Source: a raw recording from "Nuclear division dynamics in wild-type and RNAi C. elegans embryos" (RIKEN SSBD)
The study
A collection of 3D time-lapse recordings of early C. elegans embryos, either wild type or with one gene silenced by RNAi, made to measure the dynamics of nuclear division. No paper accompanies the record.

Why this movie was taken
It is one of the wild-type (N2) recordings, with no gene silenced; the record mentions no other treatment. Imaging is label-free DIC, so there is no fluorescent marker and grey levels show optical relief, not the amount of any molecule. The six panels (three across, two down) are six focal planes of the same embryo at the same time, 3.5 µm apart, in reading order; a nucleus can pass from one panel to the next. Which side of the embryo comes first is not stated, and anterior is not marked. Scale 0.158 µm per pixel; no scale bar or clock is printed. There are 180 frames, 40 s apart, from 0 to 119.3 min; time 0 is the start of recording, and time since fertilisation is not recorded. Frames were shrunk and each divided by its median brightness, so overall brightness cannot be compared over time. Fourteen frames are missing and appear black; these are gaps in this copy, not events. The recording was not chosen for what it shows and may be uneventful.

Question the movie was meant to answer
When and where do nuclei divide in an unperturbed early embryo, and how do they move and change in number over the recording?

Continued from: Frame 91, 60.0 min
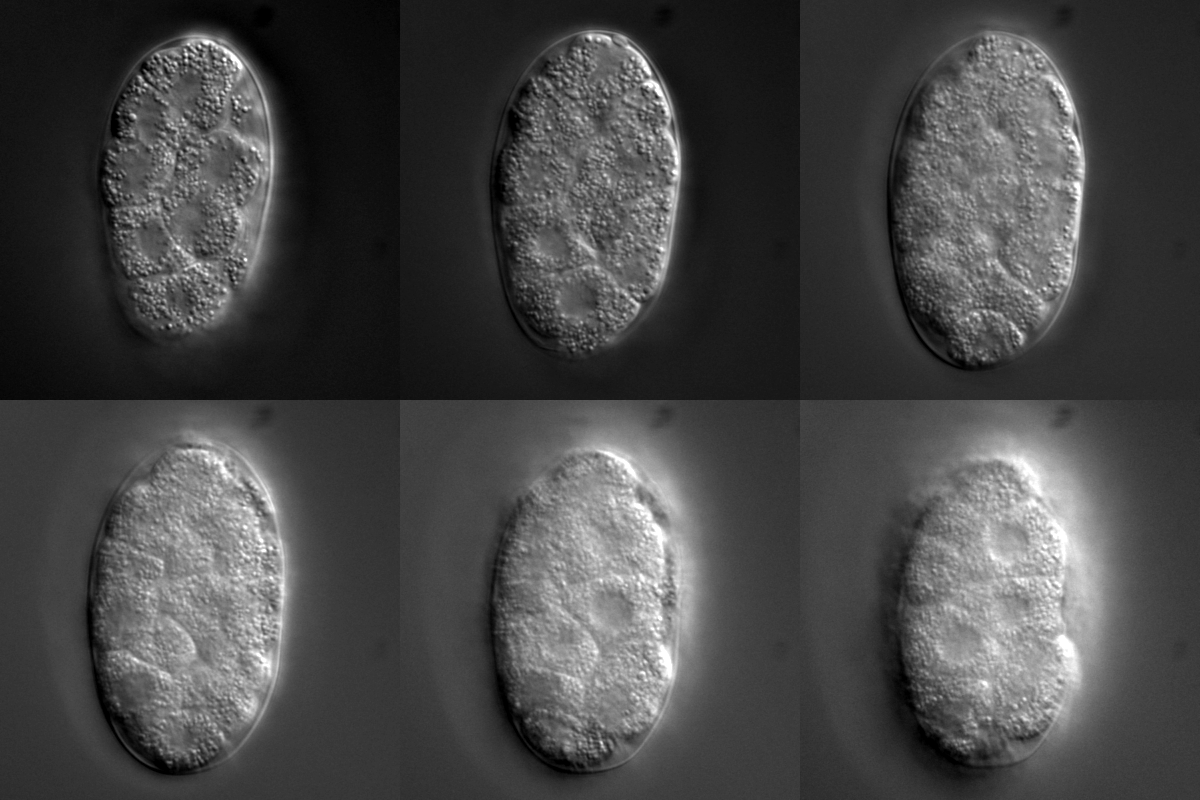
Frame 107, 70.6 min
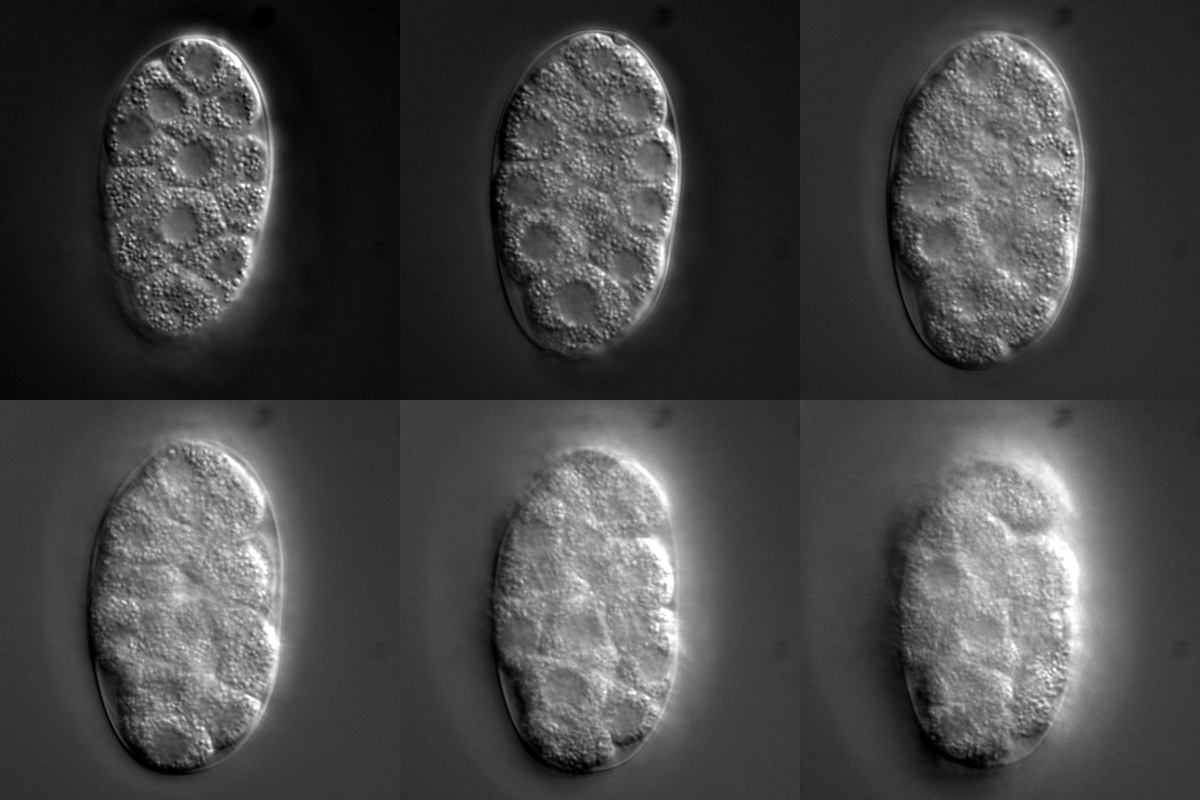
The AB cells have completed their fifth mitosis and returned to interphase, bringing the embryo to the expected 24-cell stage, with MS descendants probably now dividing toward 26. Between 60.0 and 65.3 min the ragged mitotic clearings are replaced by many smaller cells with round nuclei, which stay sharp through 70.6 min. About 16 AB cells are expected, but not every sister pair can be traced. Ca and Cp keep large, intact nuclei.

P3 has probably divided: by 60.7 min two small rounded cells occupy the posterior end at different depths, and both carry small nuclei by about 64 min. The deeper one lies nearer the gut precursors, as expected of P4, with the one at the tip probably D, but this assignment is tentative.

In the deep planes, two neighbouring cells, probably MSa and MSp, have broad clearings at 65.3 min that fade over 67.3–68.6 min; a deep cleft then cuts the anterior one's region by 70.6 min. This fits mitosis about 17 min after their birth, although the cleft could partly be a neighbour contact.

Two other deep nuclei persist, probably Ea and Ep. In other work, these cells lengthen their cycle and internalise from the 26-cell stage (PMC3583717). The anterior one is sharpest in the deepest plane at 64.6 min but one plane shallower by 70.0 min, while shallow AB nuclei keep their depth, so ingression may be starting.

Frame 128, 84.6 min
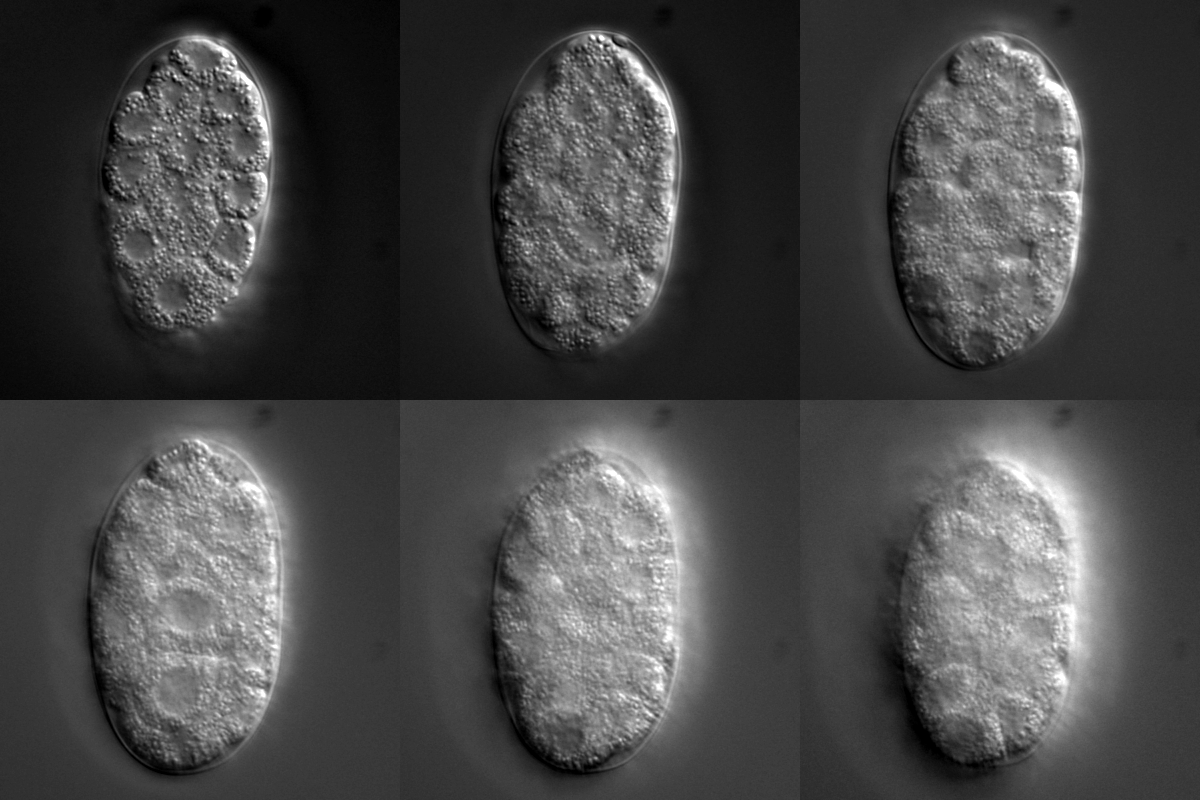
The AB cells have entered their sixth mitosis, taking the embryo beyond its expected 28-cell stage, although an exact count is not possible. Their round nuclei stay sharp to about 80.0 min, then many disappear by 82.6 min, particularly in the second plane. By 84.6 min the shallow cells contain granules and small, irregular clearings, and their rounded outer surfaces scallop the embryo's edge, as expected from near-synchronous mitotic rounding some 24 min after the previous round.

Ca and Cp divide earlier and almost together. Both keep large nuclei to 76.0 min; Cp's is lost by about 77.3 min and Ca's by 78.0–78.6 min, and smaller, often shallower nuclei replace them from 79.3–80.0 min, probably their daughters. The C lineage thus divides about 23 min after C's own furrow, before the AB cells, taking the expected count from 26 to 28.

The anterior deep cleft relaxes by 73.3 min, fitting completed division of an MS daughter.

Two large, intact nuclei, probably Ea and Ep, move inward along the long axis. The anterior one was sharpest in the deepest plane at about 65 min, is one plane shallower at 70–79 min and two planes shallower, about 7 µm, by 82.0 min. Over the same period a shallow AB nucleus keeps its plane and drifts only about 1.6 µm sideways, so whole-embryo rolling or a focus shift is unlikely. This fits gut-precursor ingression, which in other work depends on contraction of the cells' apical actomyosin (PMC3583717).

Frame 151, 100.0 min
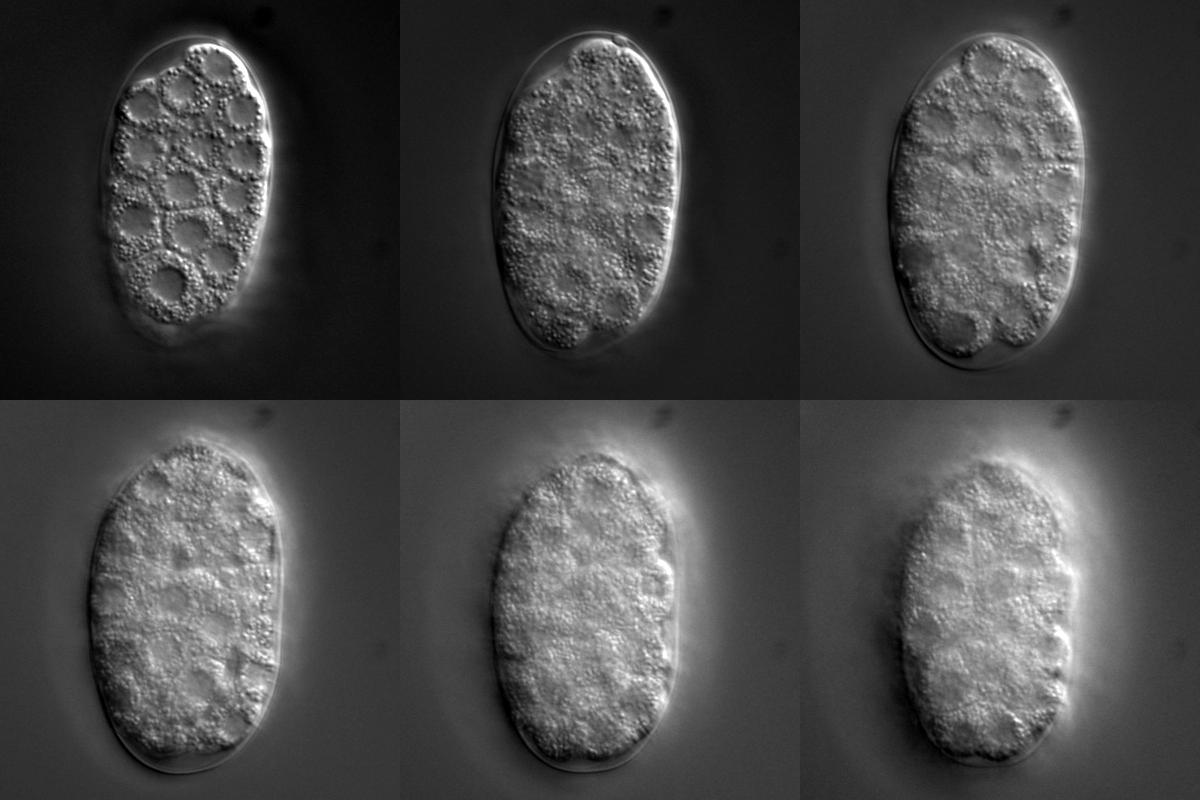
The AB cells have finished their sixth mitosis and returned to interphase, giving an expected 32 AB cells, while the gut precursors have probably entered their delayed division. Small clearings in the shallow cells resolve into round nuclei over 87.3–92.0 min. By 100.0 min the first plane holds a mosaic of about a dozen smaller cells with sharp nuclei, and the scalloped surface is smoother, as expected when rounding ends. A larger posterior nucleus persists there, probably in a C descendant.

The two large inner nuclei, probably Ea and Ep, remain sharp to 88.0 min and are both lost by 89.3 min, as expected of sisters entering mitosis together. By 88.0 min the posterior one has become sharpest one plane shallower still, so it was probably still moving inward. Their envelopes break down about 37 min after E's probable division, against about 24 min between successive AB breakdowns, which supports their gut identity. Smaller central clearings at 100.0 min could be their daughters, but four E cells cannot be traced.

Deep, probably MS-derived cells lose their clearings and sharp boundaries by 92.0–94.6 min, then regain both, compatible with another division. A posterior cleft opens by 97.3 min, but whether D divided is uncertain.

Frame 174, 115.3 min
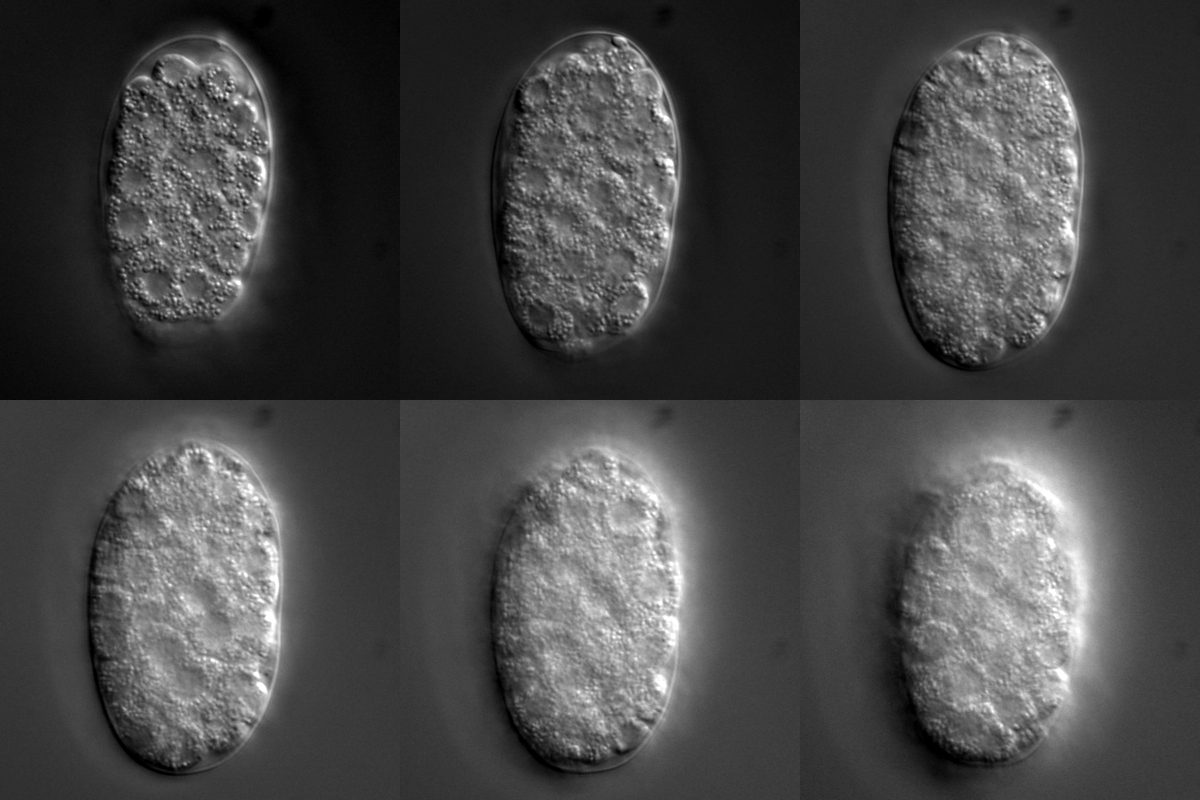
The AB cells are going through their seventh mitosis, which would raise them from an expected 32 to 64. Their shallow nuclei stay sharp to about 105.3 min, become fewer by 108.0 min and are mostly replaced by granules at 110.0–112.6 min. By 115.3 min, small round clearings in the second plane suggest that some nuclei are reforming, while rounded anterior cells still scallop the surface. Loss of individual nuclei is spread over about 6 min, so synchrony is looser, and its midpoint comes about 26 min after the last round. That is close to the preceding interval of about 24 min and much longer than the 14–17 min of the earlier rounds, probably because S phase has slowed.

The large posterior nucleus, probably a C descendant's, fades at 105.3 min and is gone by 106.0 min; two smaller nuclei lie side by side there from about 111.3 min, as expected of its daughters. Deep nuclei, probably MS-derived, fade after 108.0 min, compatible with another division.

Larger central clearings persist inside and could be the four E cells, still untraced. A small nucleated cell at the posterior tip stays distinct to 112.6 min, but D and P4 descendants cannot be told apart.

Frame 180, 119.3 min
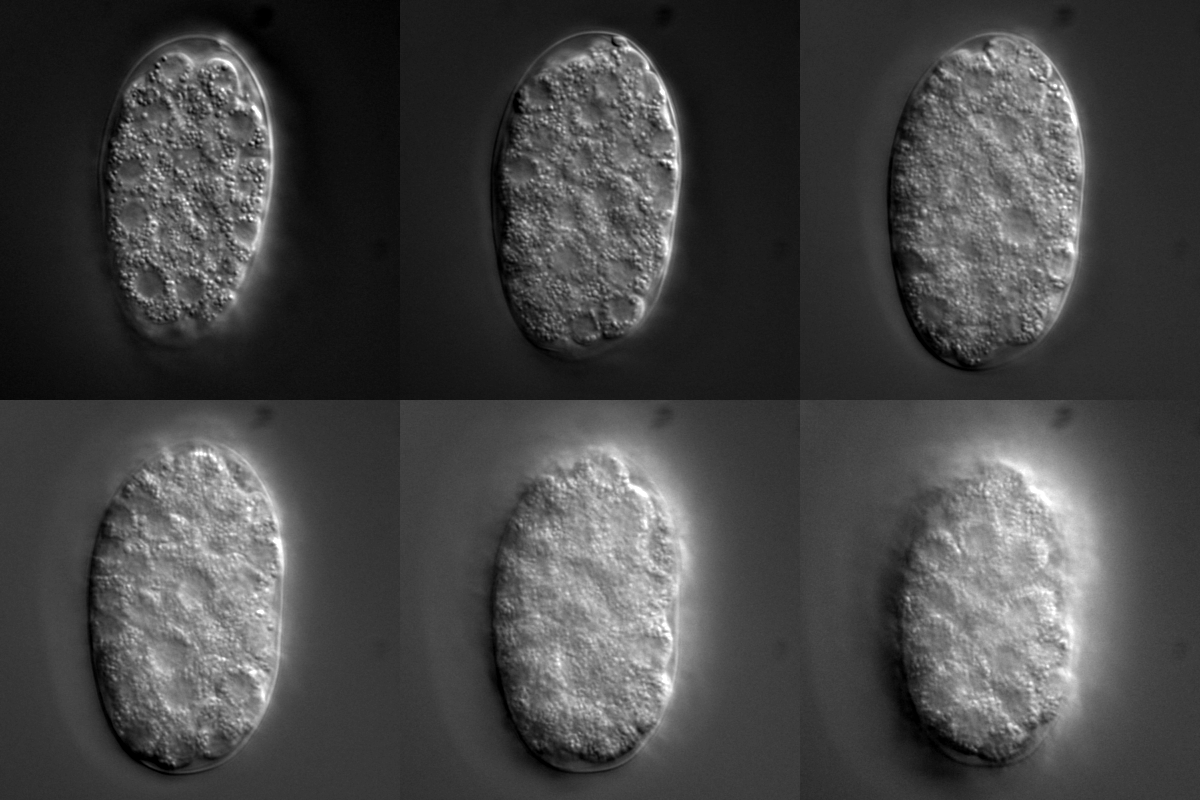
The AB cells are leaving their seventh mitosis and rebuilding interphase nuclei, which moves the embryo toward an expected 64 AB cells, although individual sisters cannot be traced. Round nuclei spread through the first two planes over 117.3–119.3 min, and the rounded anterior cells now contain nuclei and extend farther into the gap under the shell. This fits nuclear import and growth, with cortical tension falling after cytokinesis.

The paired posterior nuclei in the first plane remain side by side and distinct, supporting recent division of a C descendant. One plane deeper, a large posterior nucleus fades and two smaller ones are clear nearby by 118.6–119.3 min. They could be its daughters, but a shift in depth is also possible and the lineage is uncertain.

In the deepest plane, probably MS-derived cells regain rounded outlines from 117.3 min, compatible with mitotic exit, though focus may contribute. Central clearings persist, but neither four E cells nor new ingression can be confirmed.

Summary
The embryo divides its cytoplasm among lineages that cycle at different speeds, using polarity, spindle position and cell contacts inside a rigid shell. The pronuclear envelopes broke down between 0.7 and 2.0 min, and an off-centre furrow made larger AB and smaller P1 by about 5 min. AB entered mitosis by 14.0 min, about 2 min before P1. Its skewing spindle tipped the embryo into the four-cell rhomboid by 19.3 min. ABa and ABp broke down their nuclear envelopes at 26.7–28.0 min and divided left–right, with the probable left daughters shifted anteriorly. EMS furrowed from 33.3 min and P2 from 36.0 min, giving eight cells. Later AB rounds were near-synchronous, at about 41–46, 58–65, 80–92 and 106–119 min. MS and E followed the first of these, then C at 52.7–54.7 min and P3 last, at about 58–61 min. Ca and Cp divided together at about 77–80 min, while two probable gut precursors moved inward and entered mitosis only at 88–89 min. By the end the AB lineage was rebuilding nuclei toward an expected 64 cells. In other work, unequal PLK-1 and checkpoint activity underlie the early asynchrony (PMC7859328).

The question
The movie answers this partly: clearly to eight cells, progressively less well afterwards. Nuclei divide in the order AB, P1 (14.0–19.3 min), ABa/ABp (26.7–32.0), EMS (32.0–35.3) and P2 (36.0–38.0). The first division is off-centre and along the long axis, AB's starts transverse and skews, ABa/ABp's run left–right, and P1's and EMS's are axial. Reformed nuclei enlarge, and several move inward, such as AB's by 12.7 min and ABpl's by 35.3 min. Number rises from one to eight cells directly, then to roughly 12 (49.3 min), an expected 24 (70.6 min), an expected 28 (about 80 min) and more. Late counts, E daughters, D and P4 remain uncertain because deep planes blur, planes are 3.5 µm apart and chromosomes are unlabelled.

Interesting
1. The embryo seems to roll about its long axis at 36–41 min: AB nuclei rise through the planes while E and P3 sink or leave. Chiral cortical flows, which in other work reorient dividing early AB cells (PMC7394549), or packing against the shell could drive this. I am fairly confident of the turning, not its cause. Track labelled nuclei in embryos mounted with different compression, with and without perturbed chirality.

2. AB mitoses become more widely spaced: successive envelope breakdowns are about 14, 14, 17, 24 and 26 min apart. In other work, AB cycle length rises as cell volume falls (PMC4309120), so a changing nucleus-to-cell ratio or limiting replication factors could slow S phase. I am confident of the slowing, less of the mechanism. Combine PCNA and histone reporters, and alter embryo size or ploidy.

3. Two large nuclei, probably Ea and Ep, move inward: the anterior one shifts about 7 µm toward the interior between about 65 and 82 min. Both disappear together at 88–89 min, about 37 min after E's probable division. Delayed division may permit ingression. I am fairly confident of the inward movement, because a shallow AB nucleus keeps its plane and drifts only about 1.6 µm meanwhile, so rolling is unlikely; their identity is inferred. Use an *end-3* or *elt-2* reporter with membrane and myosin markers, and force early division.

